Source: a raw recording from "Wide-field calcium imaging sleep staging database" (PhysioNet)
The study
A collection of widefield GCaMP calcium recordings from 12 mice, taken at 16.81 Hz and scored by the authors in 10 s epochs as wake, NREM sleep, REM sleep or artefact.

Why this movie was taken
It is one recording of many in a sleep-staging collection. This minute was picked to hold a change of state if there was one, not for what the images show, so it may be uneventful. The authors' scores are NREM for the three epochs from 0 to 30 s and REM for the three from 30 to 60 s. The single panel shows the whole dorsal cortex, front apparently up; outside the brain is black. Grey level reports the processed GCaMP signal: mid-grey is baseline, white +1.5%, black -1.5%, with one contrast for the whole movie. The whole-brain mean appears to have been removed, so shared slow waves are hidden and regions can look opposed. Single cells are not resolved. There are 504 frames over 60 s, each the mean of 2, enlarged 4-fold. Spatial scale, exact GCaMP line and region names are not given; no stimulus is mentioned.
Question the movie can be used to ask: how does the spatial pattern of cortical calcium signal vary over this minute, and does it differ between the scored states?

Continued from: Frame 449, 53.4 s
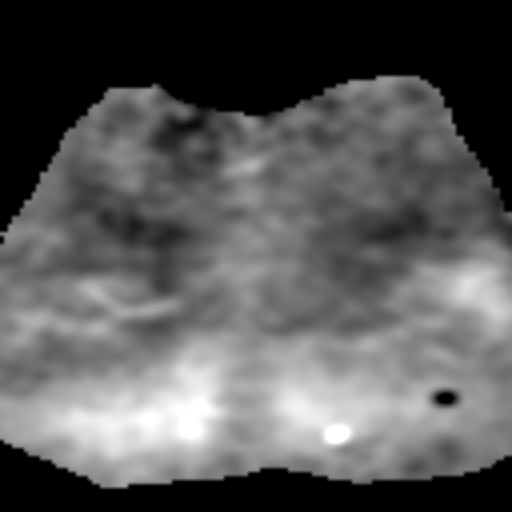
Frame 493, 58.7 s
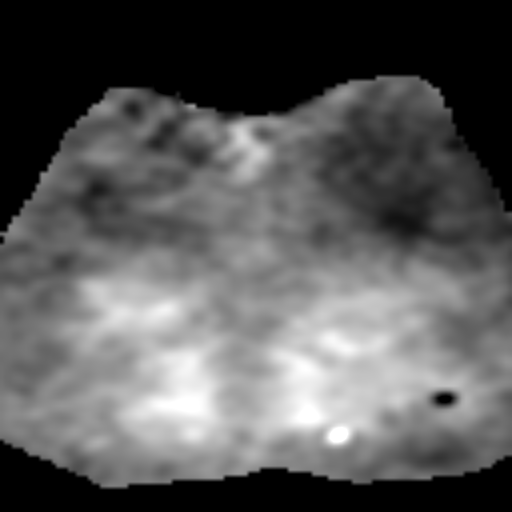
The cortex, in scored REM, weakens its posterior excess without losing it, then strengthens it over wider territory. Medial visual populations decline from about +1.2% to +0.6% by 56.0 s, never reaching baseline, while the lateral patches fade and anterolateral and frontal cortex recover part of their deficit. Visual cortex is back near +1.1% on both sides by 56.9 s. By 57.9 s the excess reaches forward into parietal cortex, and by 58.7 s it is strong there (+0.6 to +0.8%) while anterolateral and frontal areas fall, most beside the round spots, to nearly -1%. The far-lateral patch on that side does not rejoin.

Parietal recruitment may reflect cholinergic and thalamic drive reaching association areas, perhaps through visual-parietal connections. It builds over more than a second, slowly enough for blood volume, and returns to the branching outline of the early NREM trough with its sign reversed, so vessels or fixed gain may shape it. It fills the low band that separated the zones earlier, so that separation was not fixed.

Over the minute, NREM favours a front-high, parietal-low layout and later REM a posterior-high one, through a gradual change overlaid with fast reversals that weaken after NREM. One transition cannot establish a REM signature.

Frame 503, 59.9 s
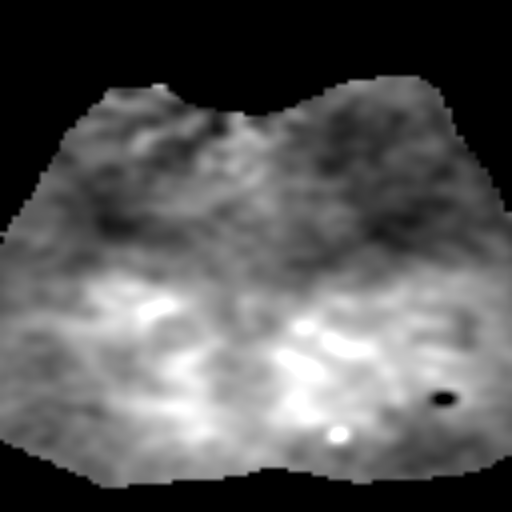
The cortex, in scored REM, sustains its posterior-high layout to the end of the minute instead of reversing it. Medial visual populations stay at about +1.1 to +1.3% in both hemispheres in every frame, while probable retrosplenial cortex between them is raised less, to about +0.5%. By 59.9 s parietal cortex is higher on both sides, and the anterolateral, probably somatosensory, deficit has deepened opposite the round spots, becoming better matched.

Medial visual cortex has now been above baseline without a break since about 46 s; in NREM it never stayed there for more than about half a second. That fits firing sustained by REM's tonic cholinergic and thalamic drive. Persistence itself does not separate the states, however, since NREM held the front-high form for nearly 5 s from 9.5 s, and a slow blood change or baseline shift could also hold the signal up. The sharp parietal streaks at 59.9 s repeat the branching outline of the opening NREM trough with the sign reversed, so vessels, motion or fixed gain probably shape them. The medial visual excess is smoother, and with its earlier rapid surges is better evidence of neuronal activity.

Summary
Cortical neurons let in calcium when they fire, and GCaMP reports the pooled activity of each patch of dorsal cortex. Recurrent, callosal and thalamic circuits probably explain why the hemispheres roughly match. Two processes run together. In scored NREM (0 to 30 s), frontal-anterolateral and visual cortex swing in opposition within tenths of a second (4.3 to 4.5, 9.4 to 9.8, 15.7 to 16.1 s), roughly at delta rate (about 1.2 to 1.3 Hz), as up and down states with different timing could produce. The two ends exchange with no measurable travel between them. These swings weaken toward and through REM. More slowly, paired parietal or posterior somatosensory patches start far below baseline (0 to 2.6 s, again to -1.2% near 22.5 s), recover by 24.6 s and turn positive at about 25.4 s, before the scored boundary. They stay raised to about 41.7 s. Visual cortex rises from 37 s, drops at 41.6 and 44.2 s, surges at 48.5 and 53.3 s, and stays high from 46 s to the end, with the front low. This fits REM's cholinergic and thalamic drive, neither of which was measured.

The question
Yes within this minute: the pattern varies and differs between the states. Per 10 s epoch, parietal patches average -0.6, -0.3 and 0.0% in NREM and +0.3, +0.1 and +0.1% in REM; medial visual cortex averages about -0.2% in each NREM epoch, then -0.1, +0.3 and +0.9%. Power of the front-visual alternation at 0.8 to 2 Hz falls to about 30% in REM. The change is gradual, starts before 30 s and overlaps: NREM shows brief visual excess (4.5, 22.3 s), and REM a low strip behind the patches (30.8, 35.2, 45.1 s). The posterior-high form is also seen in another REM recording of this mouse (Ms4-fc8), where it gives way during scored waking, and other work reports it [PMC9653484]. The front-high, parietal-low form is not prominent in this mouse's other NREM recording with 30 s of NREM (Ms4-fc3), and delta-band swings there are no larger in NREM than in waking, so neither is an established NREM signature. Mean removal hides shared slow waves and helps create opposition.

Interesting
1. The parietal patches invert: the fine outlines low at 0 to 1.8 s return low at 22 s (r = 0.94) and are high at 27 s (r = -0.67) and 59.9 s (r = -0.78). In Ms4-fc8 the same outline is high in REM (r = -0.92) and low late in waking. It is therefore fixed anatomy changing sign, probably vessels with imperfect haemodynamic correction, or fixed local gain scaling real activity. Blood volume rises greatly in NREM and REM relative to waking [PMC7758068]. Raw fluorescence, reflectance and a vessel map, with a GFP control mouse, would test this.

2. The inversion precedes scored REM by about 4.5 s. REM-like cortical maps [PMC9653484] and spindles [PMC7567828] both become commoner in the last 20 to 25 s of NREM. I have low to moderate confidence in an early transition, because scoring is in 10 s steps and blood changes may contribute. EEG, EMG and hippocampal theta aligned to many transitions would test the timing, and thalamic silencing the drive.

3. Lateral and visual zones rose separately (45.6, 48.0 s) and together (53.4 s), and the visual surges take only about 0.3 s. They may be distinct populations, with bursts like the occipital activity tied to pontine waves in other mice. I have moderate confidence in the separation and low confidence in the mechanism. Areal mapping, full-rate signals without mean removal, and pontine recordings would test it.

